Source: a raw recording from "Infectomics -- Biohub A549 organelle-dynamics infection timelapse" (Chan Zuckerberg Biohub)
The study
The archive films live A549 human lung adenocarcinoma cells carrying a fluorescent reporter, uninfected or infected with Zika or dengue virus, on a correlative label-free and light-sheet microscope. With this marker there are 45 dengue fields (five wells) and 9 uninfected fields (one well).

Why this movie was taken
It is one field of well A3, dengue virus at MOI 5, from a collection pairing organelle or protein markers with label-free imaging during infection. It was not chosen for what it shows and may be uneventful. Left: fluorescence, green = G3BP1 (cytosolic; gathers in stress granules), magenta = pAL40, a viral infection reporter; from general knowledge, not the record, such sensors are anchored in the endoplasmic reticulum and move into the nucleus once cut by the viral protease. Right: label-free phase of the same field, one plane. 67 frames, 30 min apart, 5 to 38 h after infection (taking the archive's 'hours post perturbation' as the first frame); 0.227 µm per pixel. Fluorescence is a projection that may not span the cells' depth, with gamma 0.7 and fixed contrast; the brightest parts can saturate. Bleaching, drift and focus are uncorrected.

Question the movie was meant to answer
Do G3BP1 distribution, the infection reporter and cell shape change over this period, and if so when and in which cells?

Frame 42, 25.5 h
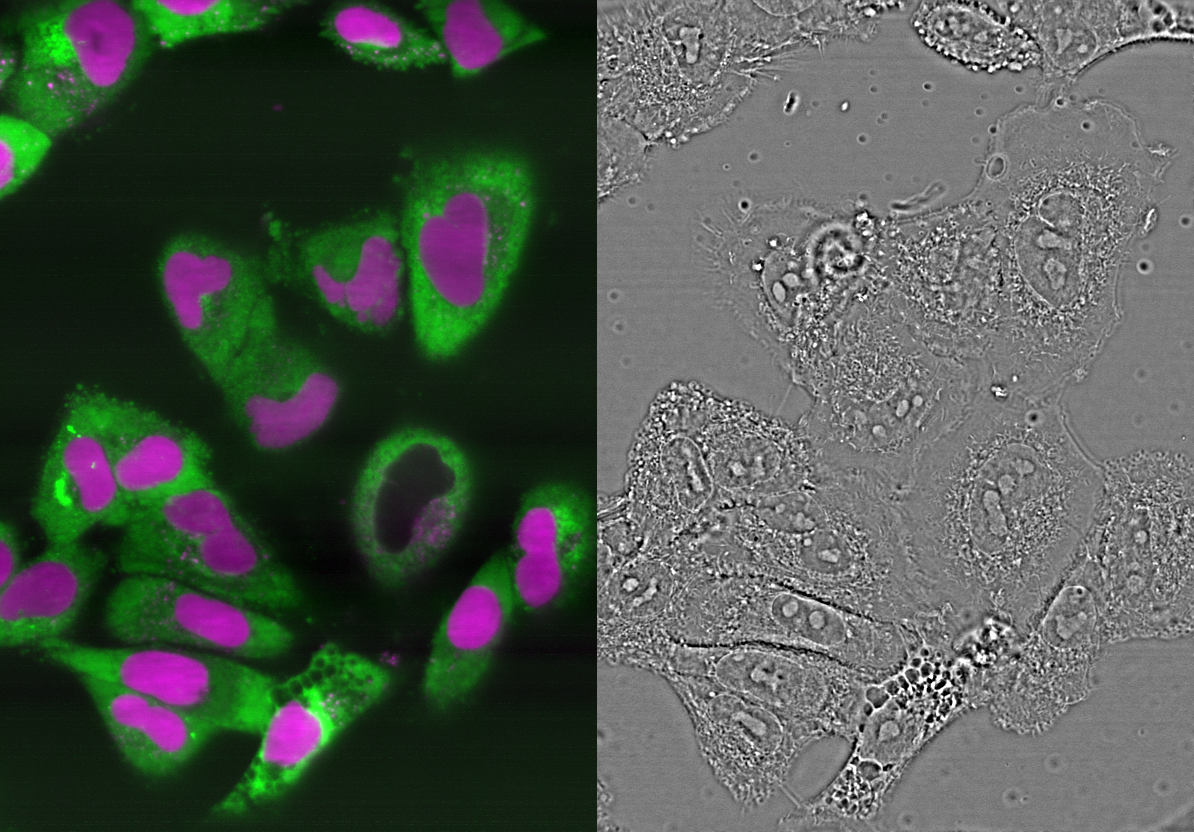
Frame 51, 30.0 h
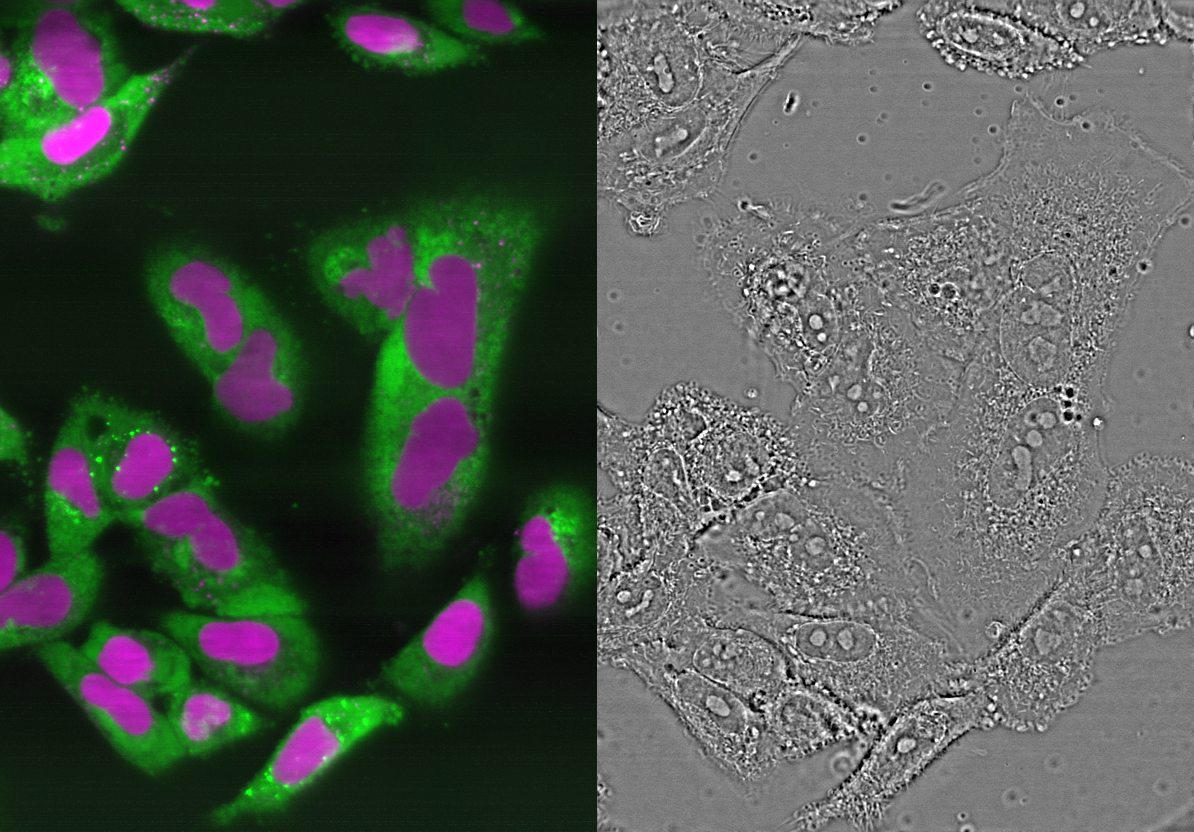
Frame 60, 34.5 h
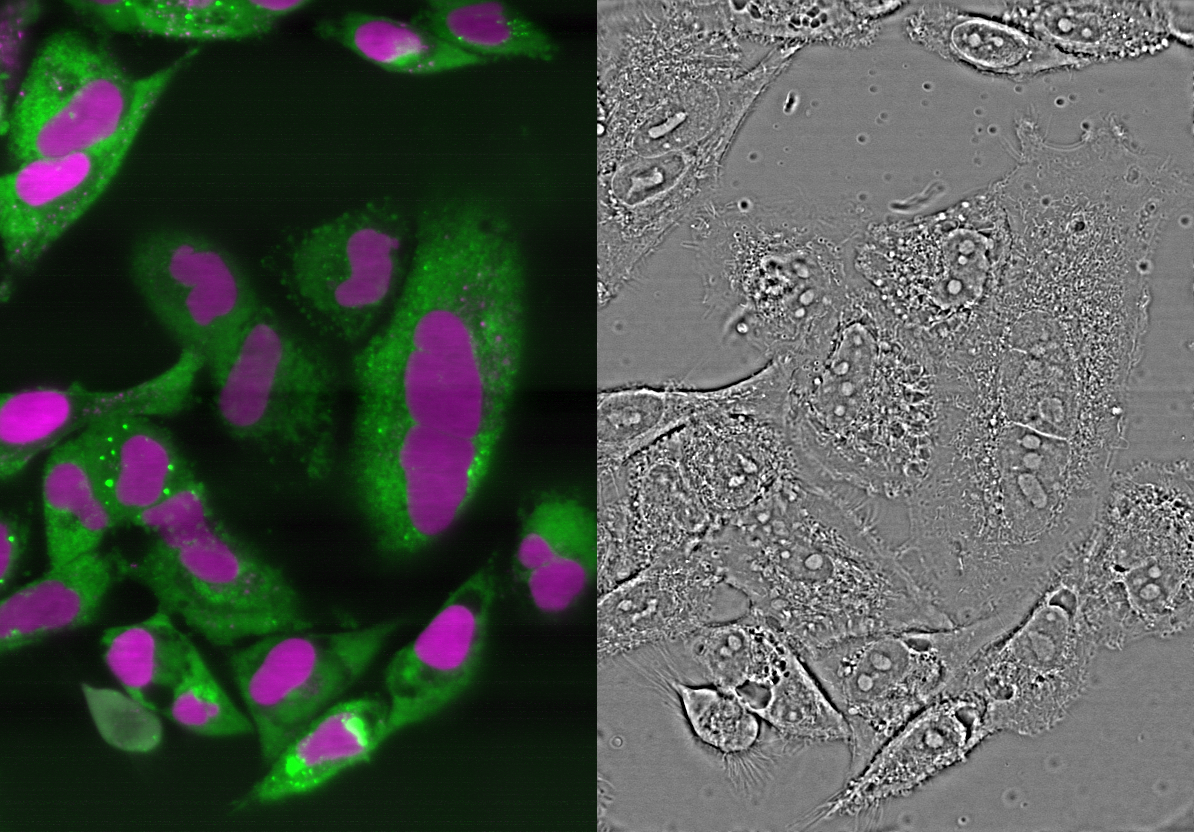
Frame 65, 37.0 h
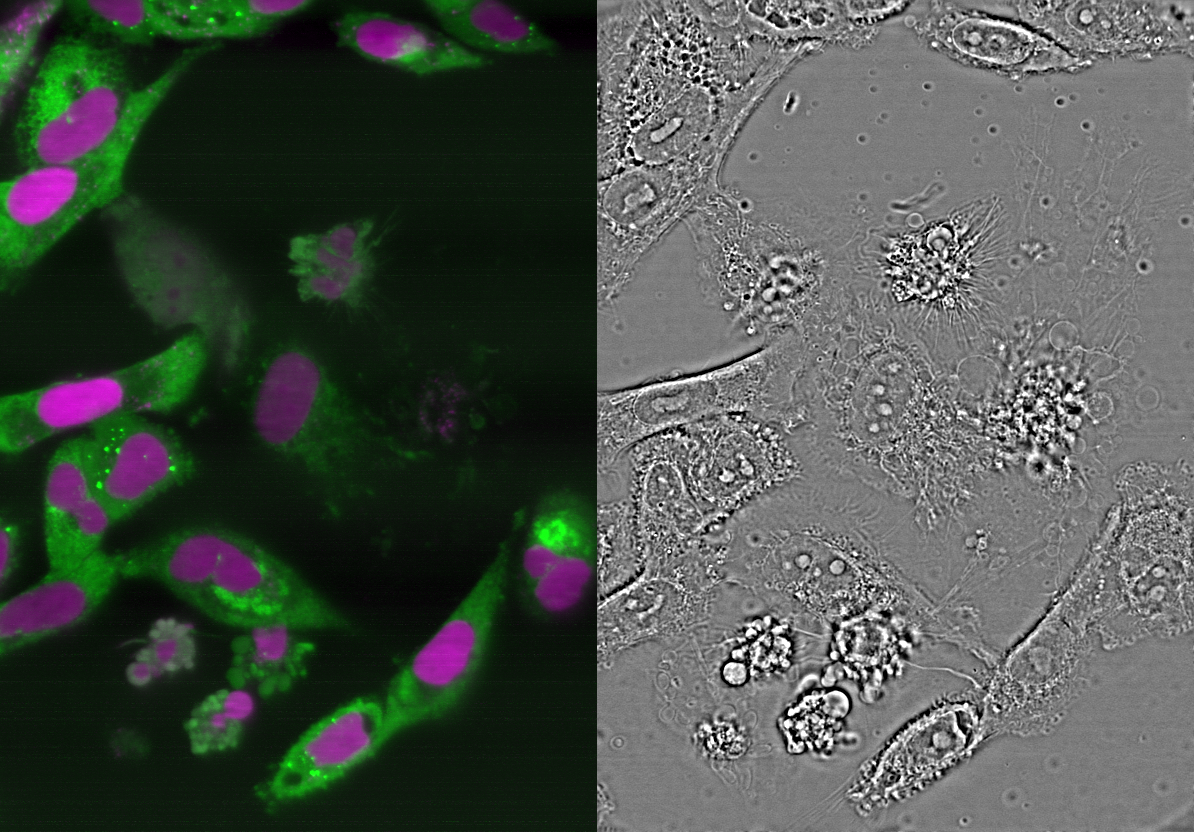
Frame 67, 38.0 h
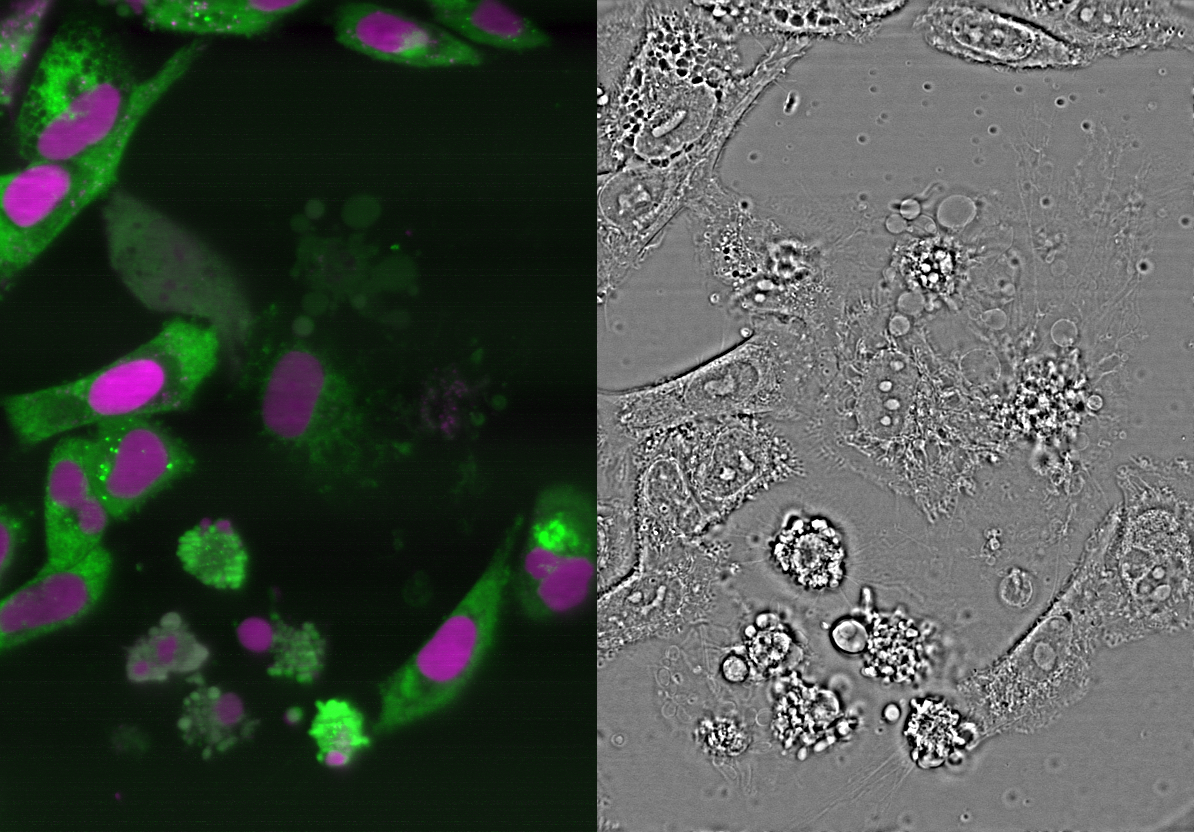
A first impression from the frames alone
A reporter-negative cell fuses with a positive neighbour, and the shared cytoplasm forms a transient burst of G3BP1 foci about 3.5 h later. Seen: the dark nucleus fills over about an hour (28.5-30 h) as a G3BP1 bridge joins the two cells. The nuclei then match in brightness and meet by about 31 h. G3BP1 is smooth until 32 h, forms foci at 32.5-34 h, nearly clears by 34.5 h, shows foci again at 35 h, and the cell collapses by 35.5 h. Known: viral double-stranded RNA can trigger PKR and stress granules, and flaviviruses often suppress this. Inference: mixing infected cytoplasm with sensing-competent, little-infected cytoplasm could expose viral RNA to an unsuppressed PKR pool, so fusion itself would start the granule response and perhaps the death. The notes treat fusion and granules as separate events. This is one cell, and tumour cells can fuse without virus.

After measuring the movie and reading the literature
One cell merges and its sensor lights up
In one pair of cells in a dengue-infected culture, a cell whose infection sensor had stayed off appears to merge with a sensor-positive neighbour and its nucleus matches the neighbour's within about two hours; the G3BP1 granules that follow 3.5 hours later are also common at that time in infected cells not seen to merge.

First, what could not be tested: there is no membrane label, no 3D stack, no PKR readout and no protease inhibitor, and this is 1 event in 5 movies viewed. Cause and mechanism are therefore inferred.

Two large cells lie in the upper right of this dengue-infected island. The upper one turned its sensor on slowly, over about 7 h. The lower one stayed off until 28 h, its reporter still a cytoplasmic haze. At 28.5-29 h a G3BP1 bridge appears, and cytoplasmic G3BP1, initially almost two-fold different, is equal by 31.5 h. A border with a third touching cell stays visible. I conclude that the cells probably fused.

The lower nucleus rose from 8 to 33 units between 28.5 and 30.5 h, ending level with the upper one. Simple sharing predicts a constant total; instead the nuclear total rose 44-63%, depending on the masks, and the lower cell's haze more than halved. The first reader listed a rising total as refuting fusion. It need not: viral protease entering the lower cell could cut the reporter already there. But the measured haze loss is too small to supply the gain, so new reporter, reporter outside the projection, or the projection itself must contribute. If it is a maximum or a thin slab, sums are not amounts, and flattening nuclei would shift them. Protease handover is about even odds.

The foci are real: about 1% or less of the pair's G3BP1 until 32 h, 7.9% at 33.5 h, 1.4% at 34.5 h, 4.6% at 35 h, then collapse by 35.5 h. A projection could hide faint foci, but not create these two pulses in smooth cytoplasm. Nothing ties them to fusion. At 32.5-38 h, 28-44% of nucleus observations in four dengue fields had foci nearby, against 0 of 44 in one uninfected field; the same nuclei recur across frames. A binucleate A2 cell gained scattered foci at 31.5 h, though the origin of its two nuclei is unknown. One B1 pair shows foci as its border fades, but its dark nucleus never fills, so it is ambiguous. An A2 nucleus also brightened fast without visible merging, so speed alone is not proof of fusion.

No paper accompanies the archive. Protease-released nuclear reporters (PMC9640912), rare oscillating granules in dengue-infected Huh7 (cited in PMC5225315) and low-pH fusion of insect cells by dengue E (PMC7767512) are known. What is left is one filmed pair in which joining coincides with sensor conversion. Membrane labels, two-colour reporters with and without protease inhibitor, and granule timing in fused against unfused cells would decide.

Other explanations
Fusion triggers granules and death through PKR: 1 event, untested; foci and collapse occur at the same hours in cells not seen to fuse. About 8%.
Pure sharing of already-cut reporter: predicts a conserved total; total rose 44-63%, but if the projection is a maximum or thin slab, sums need not be conserved. About 20%.
Coincidental primary infection with overlap: the recipient rose from 8 to 32 units in 1.5 h against 7 h for its neighbour, but an A2 nucleus rose from 9 to 18 in 1.5 h with no merging seen, so speed alone does not prove fusion. G3BP1 equalising and the lost border argue against. About 8%.
Reopening of an old division bridge: the cells were neighbours from 5 h and ancestry is unknown. About 10%; also cytoplasmic joining.
Focus, drift or contrast artefact: neighbouring nuclei in the same frames do not change in step by eye. About 2%.
Virus-driven versus spontaneous fusion: undecidable here.

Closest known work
PMC9640912 (opened at search terms): nearest for the reporter. An ER-anchored reporter freed to the nucleus by dengue protease, live, from about 8 h. Same principle; the passages seen do not describe cell fusion.
PMC5225315 (opened at search terms): nearest for the granules. Dengue and Zika suppress stress granules; none detected in DENV-infected Huh7, though it cites its group's earlier finding of few, sporadically oscillating granules (Ruggieri 2012, not opened). Differs: Huh7, lower frequency, no fusion.
PMC7767512 (opened at search terms): nearest for fusion. Dengue E protein fuses mosquito C6/36 cells at low pH. Differs: insect cells, acid shift, E protein without live virus.
PMC6071280 (abstract only): Zika E or prME fuses insect cells.
PMC9388085 (abstract only): dsRNA-driven PKR condensates.
Left as new: one filmed A549 pair in which joining coincides with conversion of a sensor-off nucleus. The search was limited.

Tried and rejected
First foci counters had about 57 hits in smooth cells; replaced by a local-median filter.
Automated search for nuclei rising from 9 to 18 units: one track, A2 at 13.5-15 h, no merging seen; it missed the known event.
Template tracking of eight other nuclei lost several; used only for the pair.
B1 pair, dark and bright nuclei side by side: border visible at 33-34.5 h, hard to see from 35.5 h, when foci appear in both; the dark nucleus never fills by 38 h. Ambiguous: not counted as fusion, but foci appearing as a border fades is a point for the first reader.
A2 binucleate cell: had a bright perinuclear G3BP1 patch from 27.5 h, scattered foci from 31.5 h; two nuclei already at early frames, origin unknown, so earlier fusion is not excluded.
Foci detector also hits 14/65 in A3 at 5-10.5 h (probably false), 1/28 and 1/26 in uninfected bins, and B1 falls from 14/39 to 10/52 before rising, so rates are approximate.
Pre-existing folder other7 was of unknown identity and is not used.

